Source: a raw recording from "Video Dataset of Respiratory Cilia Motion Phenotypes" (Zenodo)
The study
The authors filmed cilia on mouse trachea under different temperatures, drugs and ACE2 manipulations, to build a benchmark for computer analysis of ciliary motion, with beat frequencies and masks of the ciliated area. Only control movies are available here.

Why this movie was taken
It is one of 14 untreated control fields, apparently from two preparations (inferred from file names; number of mice unknown), collected as a reference and not chosen for any event. It shows live BALB/c mouse trachea in L-15 medium with 10% FBS at 22 C, within 2 days of collection, with the ciliated edge seen from the side. Grey is label-free DIC in one focal plane; there is no fluorescent marker. Single panel, 64 µm wide, 0.0998 µm per pixel; 125 frames, 8 ms apart, 0 to 0.992 s (based on the stated 250 frames/s; no acquisition timestamps). No stimulus is recorded. Each frame averages two raw frames, camera stripes were subtracted, and there is no registration. The recording is dim, so contrast stretching amplifies noise; small motionless dark specks are probably dust in the optics, and faint lines camera pattern. The direction of the larynx is unknown.

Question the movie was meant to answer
What motion, if any, can be seen along the tissue edge and in the adjacent fluid during one second without treatment, and is it periodic, uniform along the edge, or directional?

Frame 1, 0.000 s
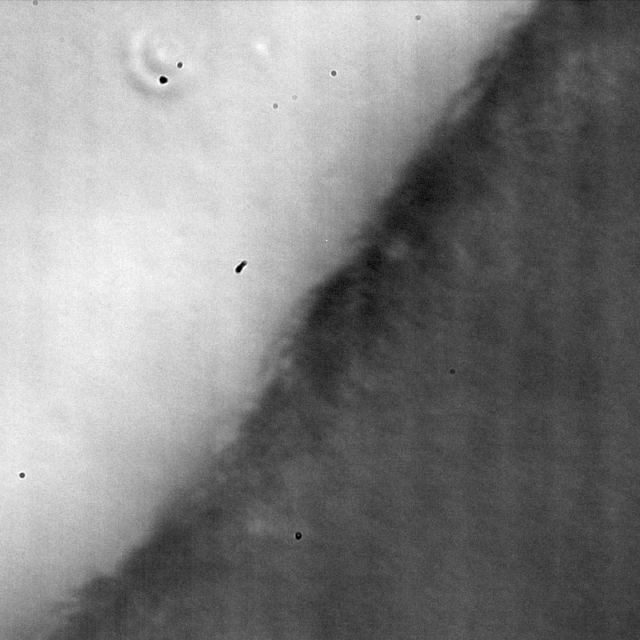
The tracheal epithelium lies along a diagonal border, its opaque tissue on one side and culture medium, in place of the airway's surface liquid, on the other. In mouse trachea generally, multiciliated cells sit among secretory cells, and each carries up to a few hundred motile cilia several micrometres long. Axonemal dyneins, powered by ATP, slide the microtubule doublets, and the anchored, linked doublets turn that sliding into bending. A fast, extended power stroke and a bent recovery stroke push fluid one way, and fluid coupling between neighbours can organise beats into metachronal waves. In the animal this carries mucus toward the larynx; beating usually slows below body temperature, so 22 C should give a moderate rhythm, probably resolvable at 8 ms intervals.

The untreated field tests whether that machinery runs without added stimulus, and whether its rhythm and direction are shared along the border. Here the apical border is continuous but uneven, with a soft fringe and faint oblique streaks in places that are probably overlapping cilia; single cilia are not resolved. One still cannot show beating. In the medium, a defocused ring-like body, perhaps a shed cell or debris, and a small bright body nearby may serve as flow tracers if they move; the sharp dark specks probably cannot.

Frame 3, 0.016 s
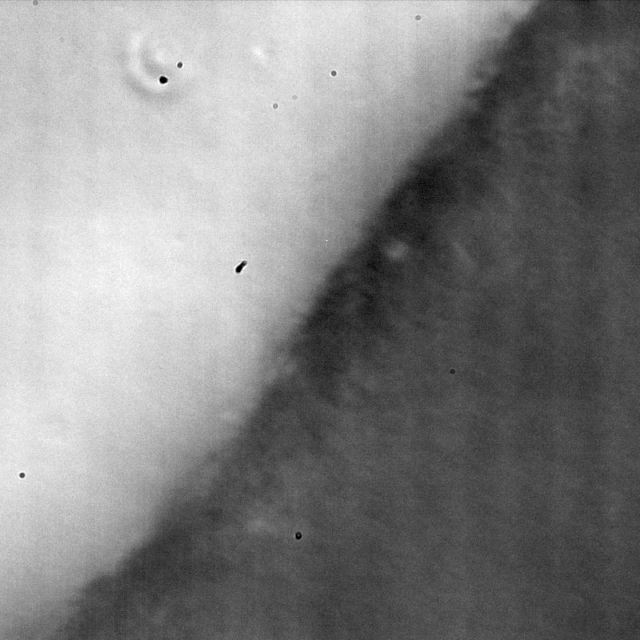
The cilia are moving: within 16 ms the fringe rearranges while the tissue beneath stays in place, so this is not stage drift. Along the border stretch nearer the ring-like body, the long streaks that lay nearly parallel to the surface give way by 0.008 s to short tufts projecting into the medium, which change again by 0.016 s. Bundles of cilia are probably swinging and bending together, driven by dynein sliding, though power and recovery strokes cannot yet be told apart. Midway along, a bulge in the fringe flattens, while at the far end the projecting streaks hold until 0.008 s and then fade. Neighbouring patches therefore seem to be at different phases, but this is too short to show a metachronal wave or a period.

The small bright body shifts about 0.6 µm, roughly parallel to the border and away from its nearer end, while the ring-like body barely moves. Cilia-driven flow could carry it, but later frames must show whether it travels or merely oscillates.

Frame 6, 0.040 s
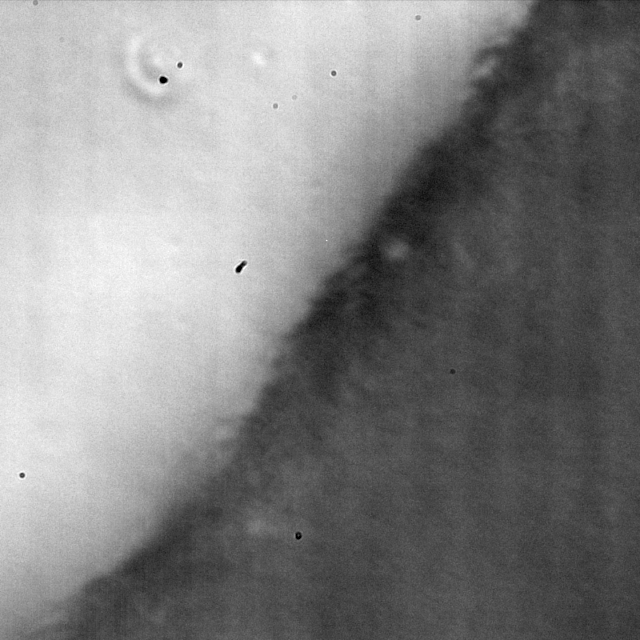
The ciliated border keeps beating, and its patches remain at different stages of the cycle. At the end nearer the ring-like body, the short tufts regroup and by 0.040 s stand out as coarser, curved bundles, probably many cilia bending together. Just further along, the fringe fills out toward the medium. Midway, a fairly smooth edge at 0.024–0.032 s becomes jagged with short projections at 0.040 s, so cilia there may be rising or swinging into focus. At the far end, streaks lie low along the surface. The underlying tissue stays still. No patch has clearly returned to an earlier shape, so 40 ms gives no reliable period or wave direction.

The small bright body moves another 0.5 µm or so, still mostly along the border away from its nearer end and slightly toward the tissue level. The ring-like body moves about 0.4 µm the same way. Two successive steps without reversal, now shared by two separate bodies, favour carriage by flow over pure jitter, at very roughly 15–30 µm/s, though a slow oscillation remains possible.

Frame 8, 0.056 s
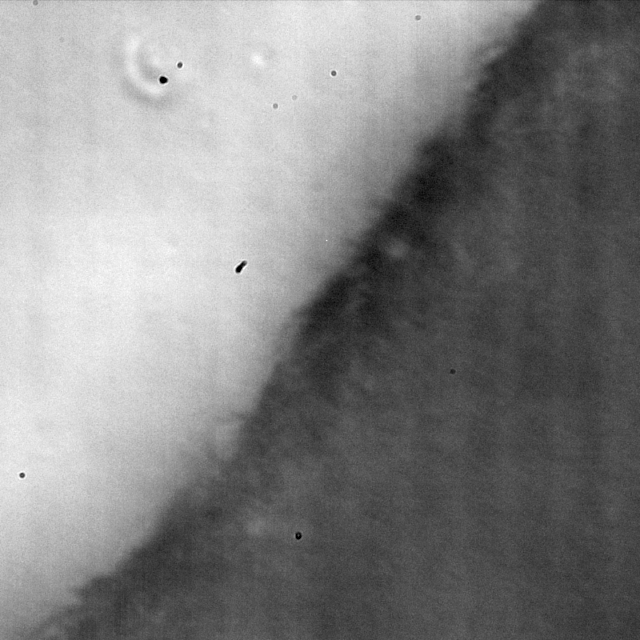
The cilia continue to beat in staggered patches, and midway along the border the stage of the beat seems to shift from place to place. Short projections that roughened one stretch at 0.040 s give way to a smoother edge there by 0.056 s, while similar spikes emerge next to it, toward the end nearer the ring-like body. Neighbouring cilia passing through the same stage slightly later would produce this, as in a metachronal wave, but one shift over 16 ms could also be bundles sweeping sideways or unrelated bundles rising in turn.

At that nearer end, the curved bundles become distinct pointed tufts at 0.048 s, then fold down by 0.056 s, leaving low streaks along the surface. These resemble the opening streaks but lie nearer that end, and the fringe as a whole does not match its opening pattern, so a full cycle has not been shown. At the far end, short projections now stand out.

Both floating bodies move only about 0.1 µm in this step, too little to judge over 16 ms. Since the start, however, they have moved about 1.0 and 0.8 µm the same way along the border, some 14–18 µm/s, so carriage by flow still fits.

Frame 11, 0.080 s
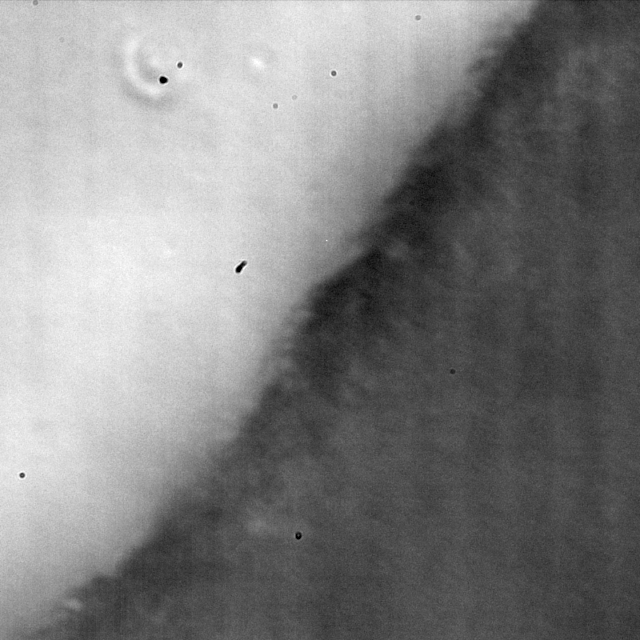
The cilia midway along the border seem to have come round once. The fringe there at 0.080 s closely resembles its opening shape, which suggests a cycle of about 80 ms or a little more, near 12 Hz. Nearest the ring-like body, low streaks at 0.056 s give way to projections at 0.064 s, a smoother fringe at 0.072 s and short tufts by 0.080 s, but the opening pattern has not yet fully returned. One approximate return cannot establish a stable rhythm, and overlapping bundles could mimic it.

Midway, the spikes subside into a smoother edge while projections rise beyond the shoulder, away from the nearer end, and spread further that way by 0.080 s. This runs opposite to the shift at 0.056 s, so no single metachronal direction can be claimed; bundles swinging one way and then back would also look like this. At the far end, projections clear at 0.064 s are lower by 0.072 s, and a thin streak lies near the surface at 0.080 s.

The fluid is moving steadily: over the first 80 ms the bright body has travelled about 1.3 µm and the ring-like body about 0.9 µm, both mainly along the border away from its nearer end. That is roughly 12–16 µm/s, which suits flow carrying both.

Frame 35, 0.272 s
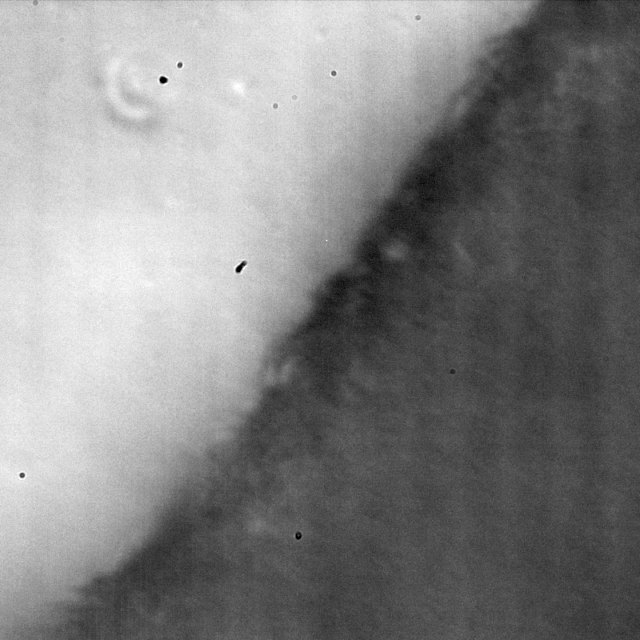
The cilia are visibly coupled to a directional flow. Since 0.080 s both floating bodies have travelled about 3 µm, roughly parallel to the border and away from the end nearer the ring-like body, while the tissue stays put. Their shared net drift, near 16 µm/s, continues the early rate and argues against independent jitter or stage drift. Coordinated power strokes probably drive it, but without stopping the cilia, a background current cannot be excluded.

Beating continues at similar vigour. At the nearer end, low streaks at 0.200 s give way to tufts and are only beginning to re-form at 0.272 s; midway, spikes seen at 0.192 s recur in much the same place at 0.272 s. Repeats of the fringe pattern at both places suggest a cycle of 80–90 ms, about 11–12 Hz.

Patches remain out of phase. Bundles midway spend most of the cycle creeping upstream at roughly 100 µm/s and then flick downstream about twice as fast; the spikes that jump along with the flow at 0.224–0.240 s fit that flick. A quick stroke with the flow and a slower return is what isolated mouse tracheal cilia do in effective and recovery strokes (PMC6197291), so the downstream swing is probably the power stroke. A shift in spikes alone therefore does not show a metachronal wave.

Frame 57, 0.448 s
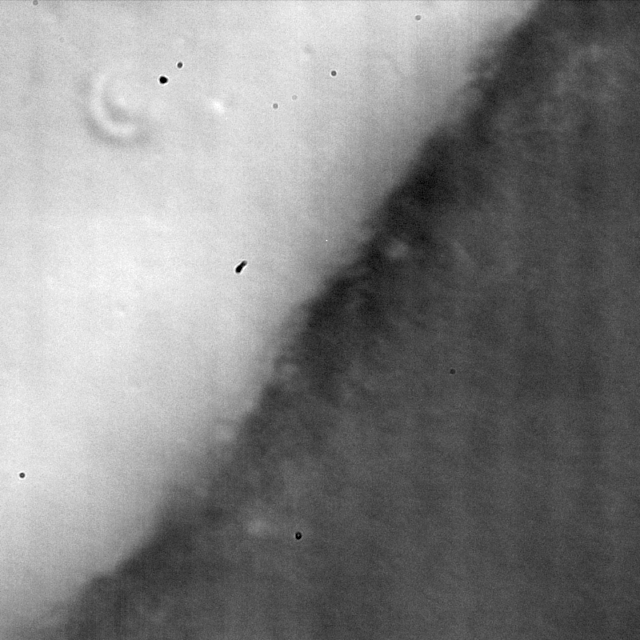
The epithelium is still in a sustained beating and transport state. Both floating bodies advance another 2–3 µm over 176 ms, again broadly along the border away from its nearer end. This is roughly 13–16 µm/s, close to the earlier drift, so flow has persisted beyond single beats. Fine specks elsewhere in the medium drift the same way, fastest near the cilia: about 20 µm/s some 12 µm out, 14 µm/s at 24 µm and 12 µm/s at 33–36 µm. A current merely passing over a fixed surface should be slowest near it, so this gradient favours fluid driven by the border, although the depths of the specks are unknown.

Midway, projections raised at 0.376 s flatten by 0.384 s, and some rise nearby at 0.440–0.448 s, but the fringe as a whole repeats best after 80–90 ms (11–12 Hz) and only loosely. At the nearer end, low streaks at 0.368 s become tufts and have not clearly returned by 0.448 s, which suits the same cycle. Between 0.376 and 0.400 s spikes appear farther along with the flow, yet most bundles at any moment are moving slowly against it, so the spikes may mark successive power strokes rather than a travelling wave. Any metachronal coordination still looks local.

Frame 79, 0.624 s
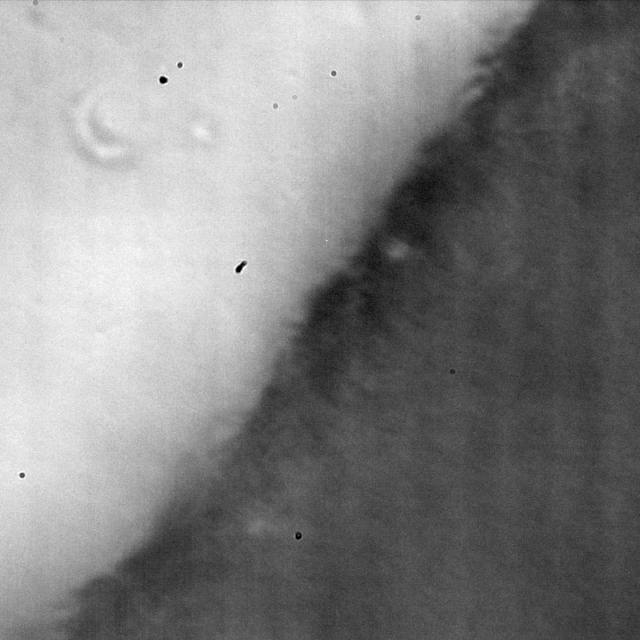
The cilia keep beating and the fluid keeps moving, with no sign of slowing or stopping. The bright body advances about 3 µm and the ring-like body about 2.5 µm, both nearly parallel to the border and in the same direction as before. That is roughly 14–17 µm/s, so sustained ciliary pumping still fits.

Midway, spikes present at 0.544–0.552 s sink into a smooth edge by 0.576–0.592 s and rise again by 0.616–0.624 s. Near the ring-like body's end, low streaks at 0.552 s recur in part at 0.624 s. Both patches support a cycle of about 80 ms (near 12 Hz), while remaining at different stages.

Beyond midway, a low bright streak moves upstream at 0.584–0.608 s, against the flow, by about 3 µm at roughly 120 µm/s. It lies close to the surface, as bent cilia do in their recovery stroke, so it probably shows bundles being drawn back for the next stroke. Neighbours doing this slightly later upstream would make an antiplectic wave, and backward-running waves are the textbook picture from immersed airway tissue, although waves on mucus-covered tracheas were found to run with transport (PMC8827335). Here stroke and wave cannot be separated.

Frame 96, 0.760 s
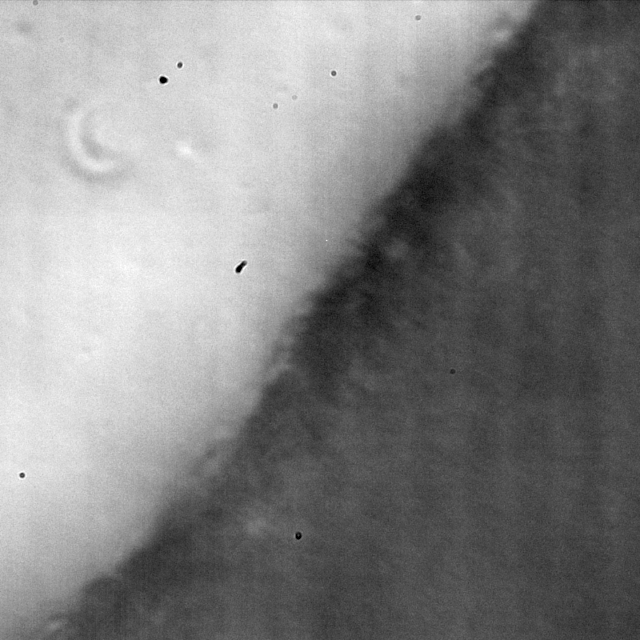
The cilia keep up a repeating beat and the fluid drift continues, so the working state has not changed. Over 136 ms the bright body moves about 2.3 µm and the ring-like body about 1.8 µm, both still roughly parallel to the border. That is about 17 and 13 µm/s, with the body nearer the cilia again somewhat faster, as expected if the border drives the flow.

Midway, one stroke cycle can be followed: bright tufts shift upstream at 0.672–0.696 s, then projections swing downstream at 0.704–0.720 s as the edge behind them smooths, and short spikes rise again by 0.760 s. Across the midway fringe, upstream movement is commoner and slower (about 125 µm/s) than downstream movement (about 160 µm/s). A quick swing with the flow and a slower return suit the unequal strokes of airway cilia, so the downstream swing is probably the power stroke, though single cilia are not resolved.

The fringe repeats best after about 80 ms near the ring-like body's end and about 88 ms midway (11–12.5 Hz). Between them, one patch takes about 96 ms and keeps it up well, so neighbouring patches probably keep slightly different time. No single wave direction is established.

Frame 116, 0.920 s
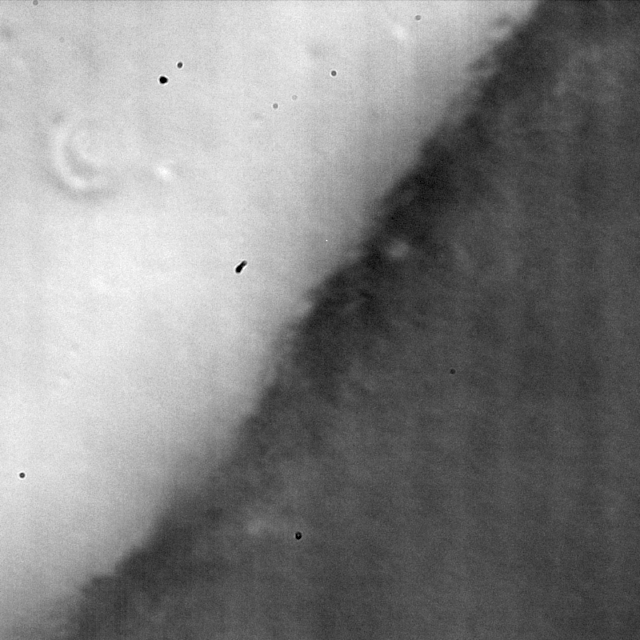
The cilia are still beating and moving fluid, with no loss of vigour. Over 160 ms the bright body advances about 3 µm and the ring-like body about 2.3 µm along the border in the same direction (roughly 19 and 14 µm/s). The body nearer the cilia remains faster, which favours propulsion from the border, though depths are unknown.

Midway, projections present at 0.840 s give way to a smooth edge by 0.880–0.888 s and return by 0.912–0.920 s, a cycle of about 80–88 ms (11–12 Hz), matching earlier cycles.

The two halves of the beat are clear in this cycle. Bright tufts first creep upstream at 0.832–0.856 s; then, between 0.864 and 0.888 s, the smooth stage spreads downstream while spikes shift several micrometres ahead of it, much faster than the floating bodies travel. Extended bundles swinging downstream in their power stroke, after a recovery stroke drawn back along the surface, would do this. A timing pattern passing between neighbours, as in a local metachronal wave, could add to it, but the same bundles moving back and forth explain both directions, so no wave direction is established.

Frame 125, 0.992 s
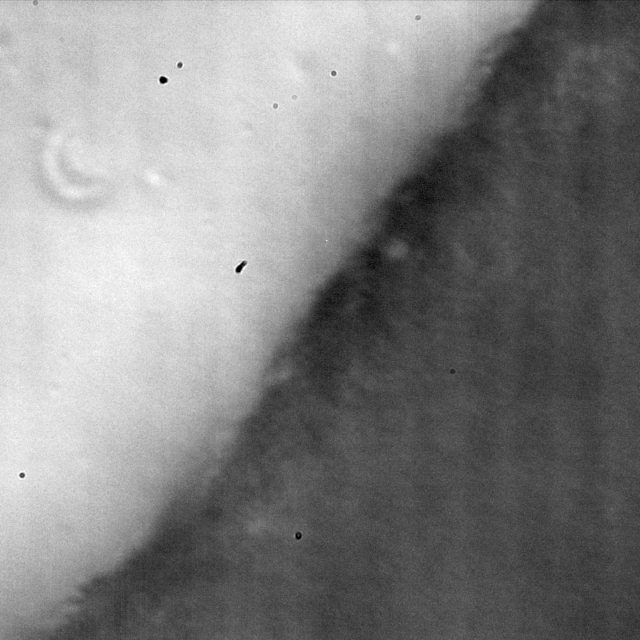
The epithelium ends the second as it began, beating without added stimulus and moving fluid one way. The bright and ring-like bodies keep their heading, each advancing about 1.1 µm in 72 ms, near 15 µm/s; over so short a step their speeds cannot be told apart. The bright body also veers slightly away from the tissue. A fainter body nearer the cilia moves the same way, at perhaps 25 µm/s, so border-driven flow remains favoured, though depths are unknown.

Midway, the spikes at 0.920 s have not returned by 0.992 s, but 72 ms is shorter than the 80–88 ms cycle seen here, so this does not count against a steady rhythm. Strong projections emerge slightly downstream at 0.960–0.976 s, then subside, leaving a smooth edge with a tuft farther along, as expected of bundles completing a downstream power stroke. Near the border's upstream end, low streaks give way to tufts while projections at the far end fall and rise again. Ciliary timing is thus uneven along the edge, yet net flow remains directional.

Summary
The multiciliated cells of the mouse tracheal epithelium beat throughout the second without added stimulus, while the tissue beneath stayed still. From other work, dynein-driven doublet sliding bends each cilium, and unequal power and recovery strokes push fluid one way. Here only bundles are resolved, but they moved unequally: midway they crept upstream for most of the cycle at about 100 µm/s and swung downstream nearly twice as fast (0.080–0.272, 0.832–0.888 s). Isolated mouse tracheal cilia also pair a fast effective stroke with a slower recovery stroke (PMC6197291), so the downstream swing is probably the power stroke.

The fringe changed by 0.008–0.016 s, and neighbouring patches were soon at different stages. From the ring-like body's end to midway it repeated mostly every 80–96 ms.

Between 0.000 and 0.992 s the bright body travelled about 17 µm and the ring-like body about 14 µm, both nearly parallel to the border and away from its end nearer the ring-like body. This drift was present from the first 80 ms and persisted. Cilia probably drive it. Beating showed no obvious decline.

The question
The movie answers most of it. Motion is clear: the ciliary fringe changes at every sampled stage, in a band above motionless tissue.

It is periodic along the upstream half and midway, at roughly 11–13 Hz, with the pattern recurring over several cycles. It is not uniform along the edge: patches differ in stage, one upstream patch repeats near 10.6 Hz and another near 13 Hz, and the downstream third repeats weakly, with added components at 14–18 Hz.

Net fluid motion is directional throughout. Flow is fastest near the cilia and falls with distance, which favours driving by the border over a passing current, although the cilia were not stopped to prove it. The unknown larynx direction prevents calling it clearance-directed. Metachronal direction remains unanswered, because the sweep of each bundle and a wave cannot be separated in this side view.

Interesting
1. Flow reaches well beyond the cilia. Fine specks and bodies drifted at about 25 µm/s some 6 µm from the beating band, 20 µm/s at 12 µm, 14 µm/s at 24 µm and 11–12 µm/s at 36 µm, and this gradient held in each third of the movie. It could be momentum spreading viscously from the ciliary layer. Confidence is good for the reach and moderate for the gradient, as depths are unknown. Beads tracked at known depths, before and after reversibly stopping the cilia, would test it.

2. Neighbouring patches, some 6 µm long, may keep their own time. A patch 12–18 µm along from the upstream end repeats every 96 ms and stays regular, while one 24–30 µm along repeats nearer 77 ms. Single cells are about this size, so each may set its own rhythm, or overlapping bundles may mislead. Confidence is moderate; recordings longer than one second with frequency maps would test it.

3. Movement within the midway fringe runs mainly against the flow (about 70–75% of moving patches in every interval). This could be slow recovery strokes, an antiplectic wave, or both. Airway studies disagree: the textbook picture has waves running backward, but waves on mucus-covered tracheas followed transport (PMC8827335). Confidence is good for the bias and low for a wave; faster top-view phase maps, with medium viscosity varied, would test it.

